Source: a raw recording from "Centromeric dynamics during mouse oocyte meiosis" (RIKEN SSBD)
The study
Confocal time-lapses of mouse oocytes in meiosis, on SUMO, PIAS ligases, Sgo2 and PP2A at centromeres, and on centromeric cohesion.

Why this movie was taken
It is one of a set of eight listed recordings of oocytes expressing tagged SUMO1, SUMO2 or SUMO3 in the conjugatable (gg) form; this one is SUMO1, going by the folder name. No drug or other treatment is recorded. Left panel: fluorescence, a maximum projection of 10 planes 2.7 µm apart, so depth is lost. Green is the tagged SUMO1 ("NG" in the file name may mean mNeonGreen); magenta is not named, probably H2B-mCherry (chromosomes). Right panel: transmitted light, middle plane only. The field is 30 µm (0.085 µm per pixel), so it may not cover the whole oocyte. There are 62 frames about 10 min apart, 0 to 611.1 min; 21 are missing and black. The stage at the first frame is not recorded. Whole-field jumps are probably microscope re-centring. Images are smoothed, gamma 0.8, with one fixed contrast per channel, so a weak channel can be mostly background; bleaching is uncorrected.

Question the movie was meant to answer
Where is tagged SUMO1 in the oocyte, relative to the magenta signal, and does this change over time?

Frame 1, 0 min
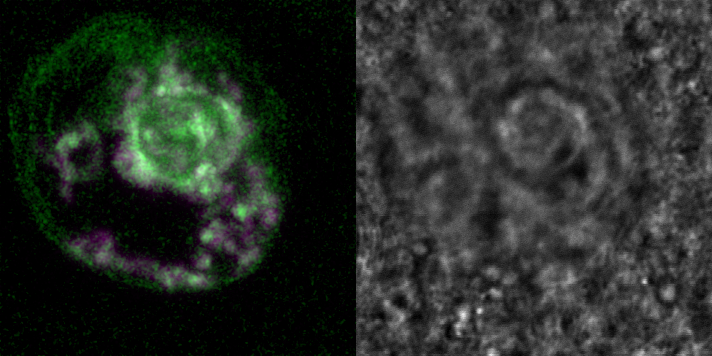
This is a fully grown mouse oocyte still in prophase I arrest, with its large nucleus, the germinal vesicle (GV), intact. The chromosomes inside are already recombined bivalents, held together by cohesin. When arrest is released, CDK1 activation normally breaks down the envelope, the bivalents condense, a spindle assembles, and homologues separate at anaphase I, while Sgo2–PP2A protects centromeric cohesin so that sister chromatids stay paired until meiosis II. SUMO is a small protein that E3 ligases such as PIAS help to attach to targets; the gg form can be conjugated, so the tagged SUMO1 shows conjugates plus any free pool. The movie asks where it goes as the chromosomes are remodelled.

Here the chromatin (magenta, probably H2B) wraps the large nucleolus, which transmitted light shows as a round body, and a second, smaller ring probably encloses another nucleolus. Other chromatin lies along the nuclear periphery. This resembles the surrounded-nucleolus state of meiotically competent oocytes. SUMO1 is strongest on this chromatin, with bright patches that could be centromeric heterochromatin, though no centromere marker is present. It also outlines the GV as a thin rim, consistent with SUMO1-modified RanGAP1 at nuclear pores in other cells. Signal over the nucleolus may be from its surface, because the planes are projected.

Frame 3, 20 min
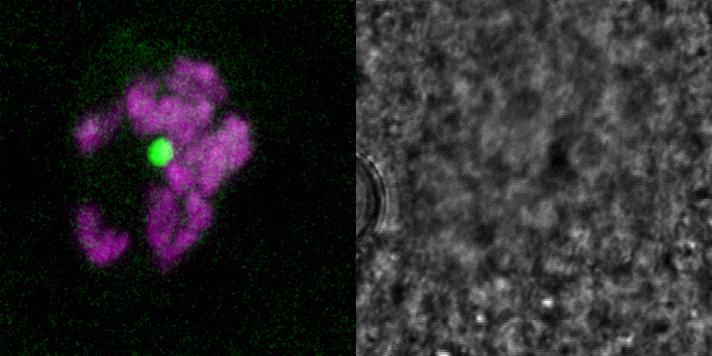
The oocyte has left prophase arrest: germinal vesicle breakdown has occurred within these 20 minutes. The SUMO1 rim of the envelope is gone, and transmitted light no longer shows the nucleolus. The chromatin that wrapped it has compacted into thick, partly clustered masses, probably condensing bivalents, as expected from rising CDK1 activity. Their stronger H2B signal fits this compaction.

SUMO1 has largely left the chromosomes, leaving only a weak trace with no clear centromeric foci. Loss of the envelope would let the nuclear pool dilute into the large cytoplasm, and SUMO proteases may also strip conjugates; the movie cannot separate these.

The remaining bright SUMO1 is in one smooth sphere about 2 µm wide, beside the chromosomes and without its own evident H2B signal. It could be a condensate of nuclear or nucleolar remnants, or an aggregate of the tagged protein. It is too round and isolated to call a spindle pole, and whether it formed now or moved into the imaged planes is unknown.

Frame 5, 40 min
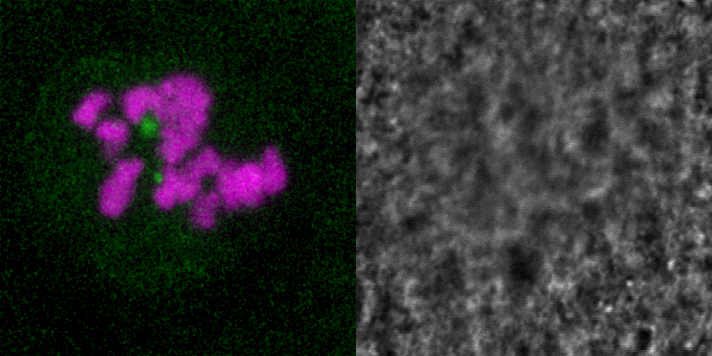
The oocyte is in early prometaphase I, and its bivalents are still condensing. H2B signal has strengthened, and the masses have resolved into shorter, smoother-edged bodies, some separate and others still overlapping in projection. The chromosomes have rearranged but not aligned, as expected while microtubules begin to gather around them; no tubulin marker shows this directly.

The SUMO1 sphere stayed bright and became slightly smaller until 30 min, then by 40 min was reduced to a dim patch against the chromosomes, with a smaller focus a few micrometres away. This is more like a condensate dissolving or breaking up than a stable aggregate, although a 2 µm body could also dim by falling between planes 2.7 µm apart.

Meanwhile a faint SUMO1 haze has grown around the chromosomes, perhaps protein released from the sphere or gathering in the nascent spindle region. The residual SUMO1 on chromatin has weakened further, and no centromeric foci are distinguishable.

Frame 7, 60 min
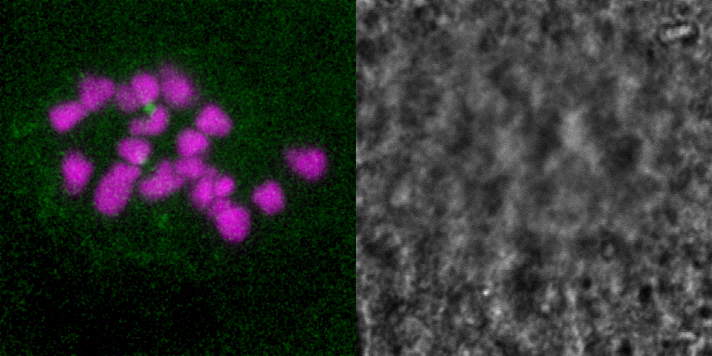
The oocyte is still in prometaphase I, and its bivalents have now individualised. The overlapping H2B masses have resolved into roughly 18 compact bodies, close to the 20 bivalents of a mouse oocyte, and some probably still overlap in projection. They have also spread from about 19 to 24 µm across, with one or two well apart from the group and no alignment yet. In other mouse oocytes, growing microtubules push and slide bivalents outward over the early spindle; that probably drives this spread, but the spindle is unlabelled.

The larger SUMO1 remnant has shrunk to about 1 µm, wedged between bivalents, but is hardly dimmer than at 40 min, while the smaller one is now a weak spot overlapping one bivalent's end. Gradual dissolution and a shift between planes both remain possible. The overlap does not establish centromeric SUMO1, since most bivalents lack a comparable spot.

The haze persists around the spread chromosomes, and faint patches now lie along a curved line outside them, bounding a zone about 20 µm across, close to the size of the former germinal vesicle. They could be envelope remnants carrying SUMO1-RanGAP1, microtubule-organising material or small aggregates.

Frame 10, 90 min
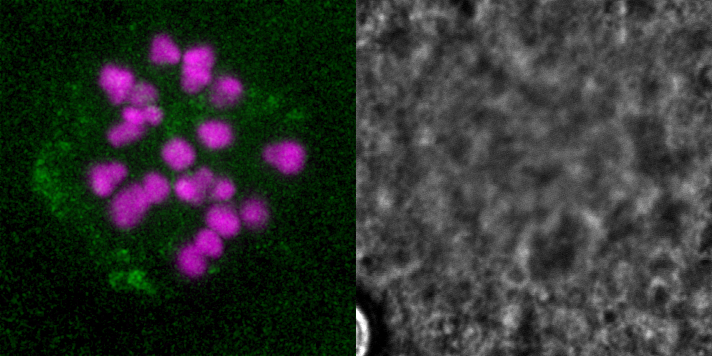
The oocyte is still in prometaphase I, and its bivalents are being redistributed rather than aligned. By 90 min the elongated group has become a broader scatter, about 18 by 20 µm, with gaps between bivalents and no plate. Microtubule pushing and sliding probably continue, though a changed viewing angle could contribute.

The new development is SUMO1 gathering outside the chromosomes. The faint outer haze of 70 min now includes brighter, irregular patches, strongest along one side and weaker opposite. They still follow a curved boundary roughly 20 µm across, about the size of the lost envelope, and another SUMO1 oocyte of this set shows the same arc more clearly. Envelope remnants carrying SUMO1-RanGAP1 are therefore my leading guess. Microtubule-organising material stays possible, because in mouse oocytes it gathers on the collapsing envelope [PMC11503394], but several scattered patches do not define two poles.

The larger SUMO1 remnant was compact and brighter again at 70 min, so its decline was not steady. By 90 min only faint signal overlaps some bivalents, without consistent centromere-like foci.

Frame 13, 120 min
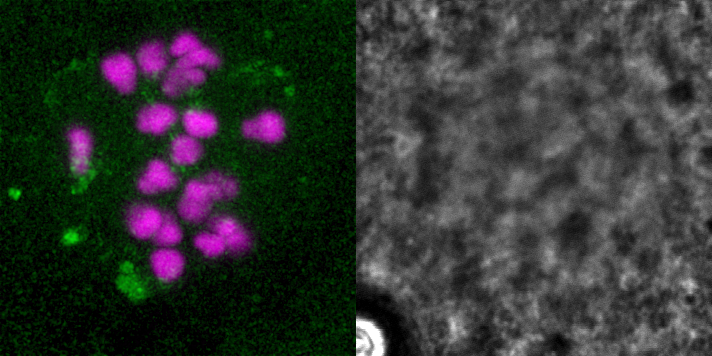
The oocyte is still in prometaphase I, but its bivalents are becoming more ordered. The broad scatter has drawn into an elongated band, roughly 21 by 12 µm, with one bivalent left out on each side. This could be the start of congression, as microtubules gather bivalents around the middle of a forming spindle with its axis across the band. It is not a tight plate, and projection or rotation could exaggerate the elongation.

Outside the chromosomes, SUMO1 has become more compact. The diffuse patches along one flank have given way to a dense body about 2.5 µm across and smaller discrete foci, while the opposite flank keeps only a faint arc and small spots. The arcs that lay around the bivalents are thus breaking into clumps, as remnants of the old envelope might if they rounded up. Clustering microtubule-organising centres or aggregates could look similar, and two matched poles are still not evident.

One outlying bivalent has SUMO1 over the end facing a patch, perhaps a centromere near pole material or simple overlap. Faint wisps border a few central bivalents, but most still lack centromere-like foci.

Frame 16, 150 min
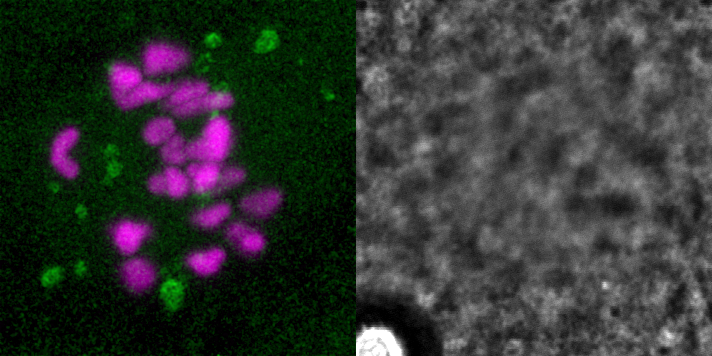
The oocyte is still in prometaphase I, and the congression I suggested at 120 min has not advanced. The band of bivalents is still about 21 µm long, now tilted and somewhat wider, with gaps and no plate. What has changed is bivalent shape: several that looked round are now elongated, many roughly across the band, as expected if microtubules are starting to pull homologous centromeres apart while chiasmata hold them together. Others point along the band, so orientation is mixed at best, and some of the change could be rotation. One bivalent remains well outside the group, bent into a C.

Outside the chromosomes, SUMO1 has lost its faint arcs and is now in discrete, rounded bodies up to 2–3 µm across. They lie near both ends of the band and along one flank, a poor match to two poles facing its sides; unsorted microtubule-organising material or aggregates remain possible. The outlier, if the same bivalent, no longer has SUMO1 over its end, favouring chance overlap. A few SUMO1 wisps touch bivalents, without consistent centromeric foci.

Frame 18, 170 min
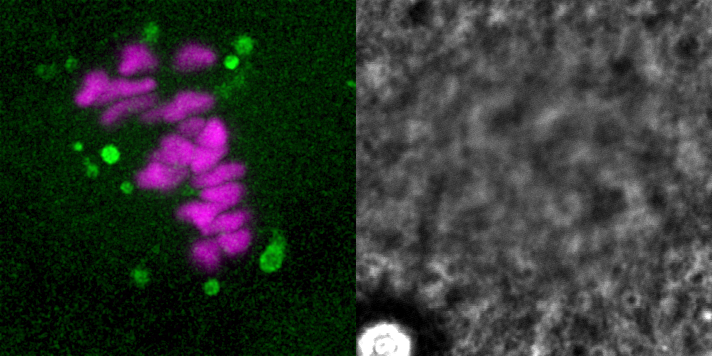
The bivalents are now congressing and probably becoming bioriented in late prometaphase I. The gapped group has tightened into an oblique band about 20 by 7 µm, and the C-shaped outlier is no longer separate; it has probably joined the band, though it could have left the imaged planes. Most bivalents now lie stretched side by side across the band, replacing the mixed orientations at 150 min. Rotation alone would not make them parallel, so microtubules are probably pulling homologous kinetochores toward opposite sides while chiasmata, held by arm cohesion, resist. The band still bends and has gaps, so this is not yet a tight metaphase plate.

SUMO1 has become more concentrated in round bodies outside the chromosomes, two of them markedly brighter, while some neighbours remain dim. They lie on both flanks and near the band's ends, so compaction continues without two clear poles; condensates or aggregates fit as well as microtubule-organising material. The outward-facing bivalent ends lack consistent SUMO1 foci, so tension is not accompanied by visible centromeric enrichment here.

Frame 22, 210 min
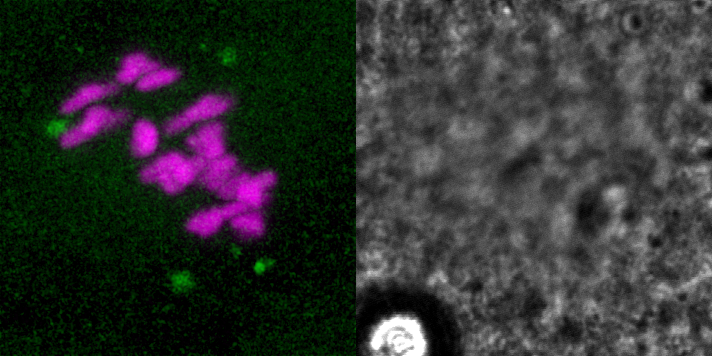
The bivalents remain in late prometaphase I, under probable bipolar tension but not settled on a plate. Many are still stretched roughly parallel across the band, some to about 6 µm, as expected when microtubules pull homologous kinetochores apart and chiasmata resist. But the tightening at 170 min has not held: one end of the band has opened into separated bivalents on both sides of its axis, while the other stays crowded. One compact bivalent in the gap points differently, so it may be poorly oriented or seen more end-on. Homologues have not separated into two sets, so this is not anaphase.

SUMO1 bodies have become fewer and dimmer, with about four left, so the compaction I described at 170 min did not continue. Around 180 min, one large body appeared as a shell with a dim core, better suited to a hollow condensate or membrane-bound remnant than a solid aggregate. They may be dissolving, but rotation could also carry them out of the imaged planes. SUMO1 still shows no consistent foci at bivalent ends.

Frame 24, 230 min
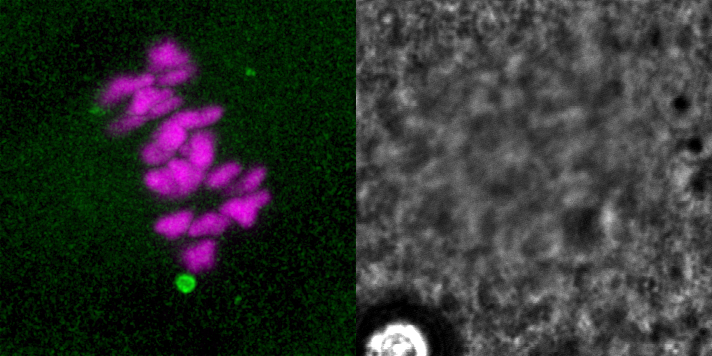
The bivalents are moving closer to a common equator while remaining in late prometaphase I. Their long axes have kept much the same direction since 210 min, but the band has swung to lie nearly perpendicular to them and the group that had opened at one end has drawn back in. A simple turn of the whole spindle would have rotated the bivalents too, so individual bivalents have probably slid along the spindle axis as kinetochore forces rebalanced, though a tilt in depth could contribute. The band, about 20 µm long, is still staggered, with a gap near its other end. Homologues remain joined.

SUMO1 now marks one bright shell about 1.7 µm across beside the terminal bivalent, while the other bodies are small or faint. This strengthens the hollow-body reading, but weakens my suggestion that all the bodies were dissolving. A SUMO1 spot over a central bivalent at 220 min did not persist, so it was probably a passing overlap; consistent centromeric foci are still absent.

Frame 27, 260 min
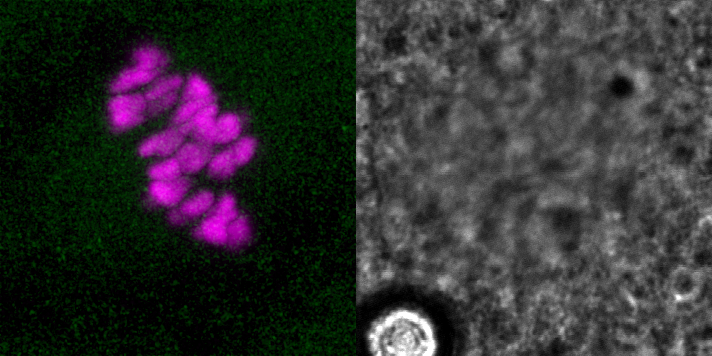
The bivalents remain joined in late prometaphase I, and their alignment is improving only slowly. By 260 min the band has shortened slightly to about 19 µm and its terminal group has drawn in, but it is still staggered and about two bivalents wide in places. Most bivalents keep their long axes across the band, so probable bipolar tension persists while microtubule forces shift them along the spindle axis. Some look shorter or rounder, perhaps because they are tilted in depth.

SUMO1 has now lost its last bright body. At 240 min the shell was smaller and dimmer, and had moved about 2.5 µm relative to the terminal bivalent, so it was probably not anchored there. By 260 min it is gone, along with the flank patches. This favours dissolution, although movement out of the imaged planes remains possible, and argues against these bodies being lasting spindle-pole components. Only a faint haze remains, weaker than at 170 min although H2B has kept its brightness, and it shows no centromeric foci; weak conjugates could be below detection.

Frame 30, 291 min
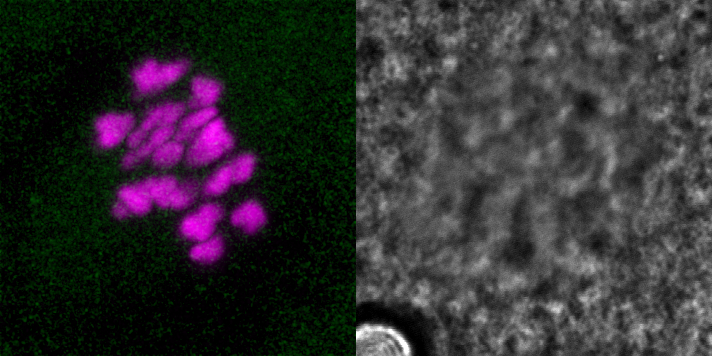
The bivalents are still joined in prometaphase I, and the band they form now looks wider. Its full width has grown from about 10 to 13 µm, starting by 270 min, while its length is still about 18 µm. Gaps have opened, and compact bivalents now sit apart on both flanks. Some bivalents may have slid along the spindle axis; in other mouse oocytes, stable kinetochore–microtubule attachments build up only over hours, and such back-and-forth movement is common. A tilt would explain the change as well: a disc-like belt of this size need lean only about 10–20° to look this wide, which would shorten its bivalents by less than a tenth. The several that remain 4–6 µm long and parallel therefore do not separate the two. Homologues have not separated into two sets, so chiasmata evidently still hold.

SUMO1 shows no bright bodies or centromeric foci on the bivalents, and the surrounding haze is fading further. One small SUMO1 spot beyond a terminal bivalent at 270 min was gone by 281 min, so some remnants may be passing in and out of the imaged planes, and complete dissolution is not shown.

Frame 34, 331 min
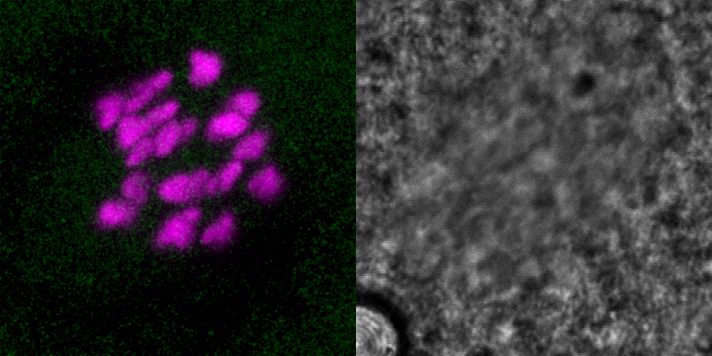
The bivalents are still joined in prometaphase I, now in a looser-looking arrangement. By 331 min they form a loose ring about 17 by 16 µm, with a central gap that first opened at 321 min and at least one well-separated bivalent.

In other mouse oocytes, prometaphase bivalents collect as a belt at the rim of the future spindle equator, and stretched ones fill its inside later [PMC12457643]. Such a belt seen at a lean of about 20–30° would look like this ring. Sliding of bivalents along the spindle, with unstable kinetochore attachments, would also open the group. Many bivalents remain slender and parallel, and transmitted light shows a smooth, finely streaked zone running the same way, probably the organelle-poor spindle, so the axis lies mostly in the plane; but that still allows a modest tilt, and worsening alignment is not established. The gap is not anaphase: elongated bivalents still span the middle, roughly 18 bodies remain rather than two homologue sets, and total H2B is unchanged.

SUMO1 stays weak, without bright bodies or centromeric foci, so this rearrangement brings no detectable SUMO1 recruitment.

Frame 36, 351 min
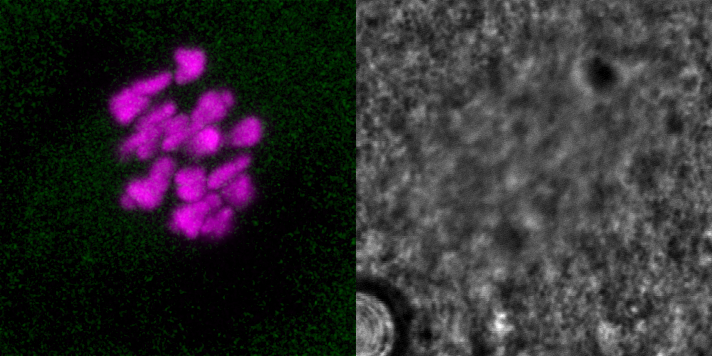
The bivalents appear more compactly grouped than at 331 min while remaining joined in prometaphase I. The group has narrowed from about 16 to 13 µm, with little change in its length. Bivalents on both flanks lie farther in, and others now occupy much of the central gap, which was already smaller at 341 min. Several keep their slender, parallel orientation, and the streaked, probably spindle, zone still runs the same way. Kinetochore microtubules may be pulling bivalents back along the spindle axis, but a leaning belt turning back by some 10° would narrow the group just as much in projection. One bright bivalent has become rounder, perhaps turning more end-on, which shows that at least some reorientation in depth is happening.

The group is still two or three bivalents wide, with one left apart near its end, so it is not seen as a tight plate. The loose ring of 331 min was a passing view or arrangement.

SUMO1 remains weak, with no bright bodies or centromeric foci accompanying the change.

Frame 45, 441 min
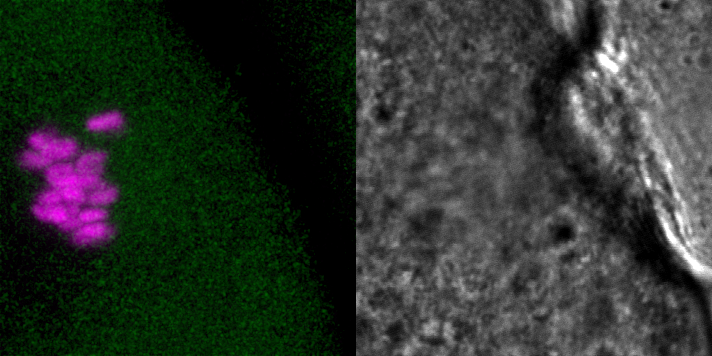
The homologues have almost certainly separated: anaphase I fell in the unrecorded 40 minutes between 401 and 441 min, about 6.5–7 h after germinal vesicle breakdown. Until 401 min the bivalents were still joined, in a group about 16 by 14 µm whose central gap reopened at 361 min and later partly filled.

By 441 min the total H2B signal in view has fallen by half, while individual chromosomes are as bright as before. They form one set, about 8 by 10 µm with one outlier, roughly 13 µm from the oocyte surface. The chromosomes are also slimmer, about 1.6 µm wide instead of 2–2.5, some 3 µm long and mostly parallel, as expected of half-bivalents pulled toward one pole. Two other SUMO1 oocytes of this set show the same halving once one anaphase set has left the field. Separase has presumably cut arm cohesin, while Sgo2–PP2A keeps sister chromatids joined at the centromere. The partner set and a polar body are not visible; the field has jumped, so the partner probably lies outside it or outside the planes.

SUMO1 haze ends sharply at the oocyte's edge, so it includes real cytoplasmic signal. The chromosomes are no brighter in SUMO1 than their surroundings and carry no foci, but a brief recruitment during the missing anaphase would not have been seen.

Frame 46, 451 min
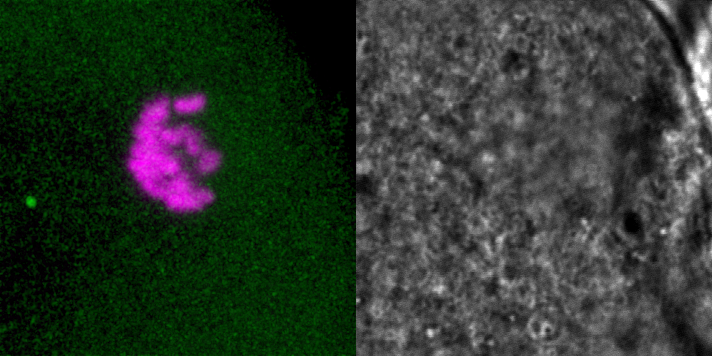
The separated chromosome set is packing together, as in telophase I. The loose, parallel group at 441 min is now a dense crescent about 10 by 8 µm, convex toward the oocyte interior, with short bodies on its open, cortical side. Most of the gaps between chromosomes have gone in 10 minutes, and the outlier has closed in. Total H2B stays at about half of its value before 401 min, so this is one homologue set clustering, not a plate of joined bivalents; packed crescents of the same kind follow anaphase I in other SUMO1 oocytes of this set. The clustered dyads will need to be captured again by microtubules to build the meiosis II spindle. About 11 µm of cytoplasm on the interior side, now in view, holds no second set, and no polar body shows at the nearby surface, so the partner lies beyond the field or the planes.

SUMO1 is not enriched on the packed chromosomes. Its one bright spot, about 0.9 µm, lies some 8–9 µm away in cytoplasm that was outside the previous field, so it need not be new.

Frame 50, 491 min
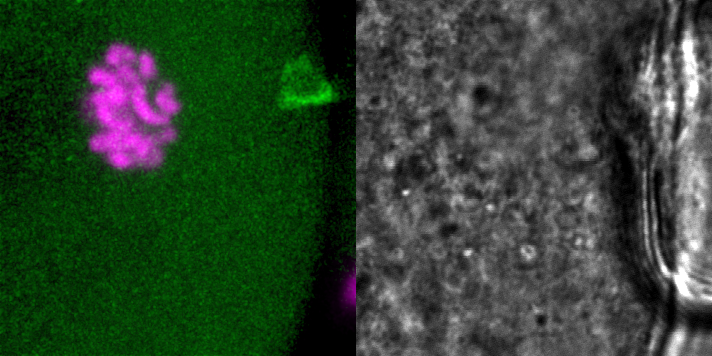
The oocyte has probably finished extruding its first polar body. An H2B signal now lies beyond the oocyte's edge, about 24 µm from the main group, where polar-body chromosomes could be; a trace was already at the field's edge at 481 min. It is cut off by the field, so neighbouring material remains possible.

The crescent of 451 min is replaced by a rounder cluster, about 8 by 11 µm, with short and curved bodies projecting from it and becoming clearer after 481 min. These are probably sister-chromatid pairs kept together by protected centromeric cohesin as a meiosis II spindle forms, though turning could also change the cluster's outline.

SUMO1 newly marks a wedge about 5 µm across at the cortex, some 8 µm from the chromosomes, brightest along one side and already partly visible at 481 min. It may be the midbody region left by polar-body extrusion; mouse oocytes build a large, capped meiotic midbody at this stage [PMC10654508], and other oocytes of this set show a similar bright SUMO body near the polar body after anaphase I. It lies well off the straight line between the two H2B signals, so without tubulin or a midbody marker this remains a guess. The chromosomes still lack SUMO1 foci, while the cytoplasmic haze has brightened since 451 min.

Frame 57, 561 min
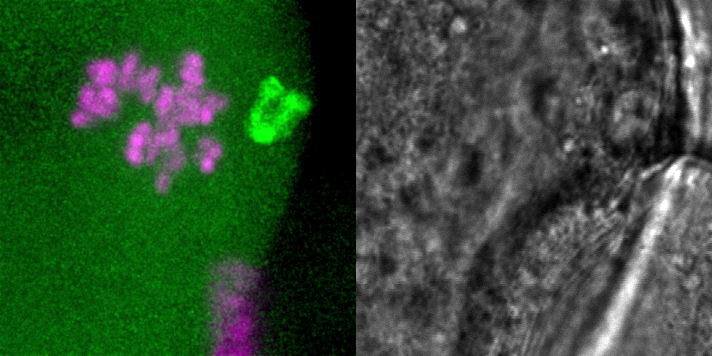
The oocyte has completed meiosis I and is probably in prometaphase II. The H2B signal beyond its edge now lies over a rounded, granular cell between oocyte and zona in transmitted light, so it is almost certainly polar-body chromatin. It is fainter and more diffuse than the compact mass of 511 min, which could mean decondensation, degeneration or poorer focus.

The oocyte's chromosomes have opened from a packed group into separate short bodies scattered over about 13 by 12 µm. Several have two lobes, as expected of sister chromatids joined at their centromeres, so protected cohesion probably persists while meiosis II microtubules spread them.

SUMO1 at the cortex has brightened and turned from a wedge into a closed shell about 5.5 µm across, matching a round body in transmitted light. It lies in the oocyte near its border with the polar body, although some 17 µm from the polar-body chromatin. Similar bright bodies near this border in other oocytes of the set keep a midbody or its remnant as the leading guess; a SUMO1-coated vesicle or condensate would also give a closed shell. Chromosomes have come within 2 µm of it in projection, yet carry no SUMO1 foci. The cytoplasmic haze has brightened further and is equal over the chromosomes and around them.

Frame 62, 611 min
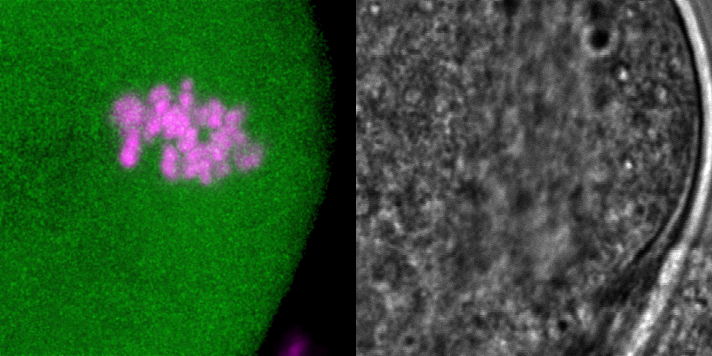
The oocyte's chromosomes are congressing in probable prometaphase II. Their scatter persisted at 571 min, then narrowed from about 12–14 to 9 µm by 591 min, as one last outlier rejoined. That outlier had two clear lobes, supporting paired sister chromatids and surviving centromeric cohesion. The band, about 13 by 9 µm, now points toward the cortex about 5 µm away. A smoother, streaked zone crosses it in transmitted light, possibly a spindle parallel to the surface, as in other mouse eggs. Gaps remain, so metaphase II is not established when recording ends.

The polar-body H2B formed a hollow ring beside a denser mass around 581–591 min, suggesting partial decondensation or degeneration, before most moved out of view.

The SUMO1 shell shrank to a curved strip touching one chromosome in projection at 571 min, a faint arc at 581 min, then vanished, through disassembly, as of a midbody remnant, or through oocyte rotation. The haze kept brightening to the end. Tagged SUMO1 was therefore clearly enriched on chromatin only around GV breakdown; afterwards it appeared as cytoplasmic haze and transient bodies, no stronger on the chromosomes than around them and without consistent centromeric foci, though weak or brief conjugates could be missed.

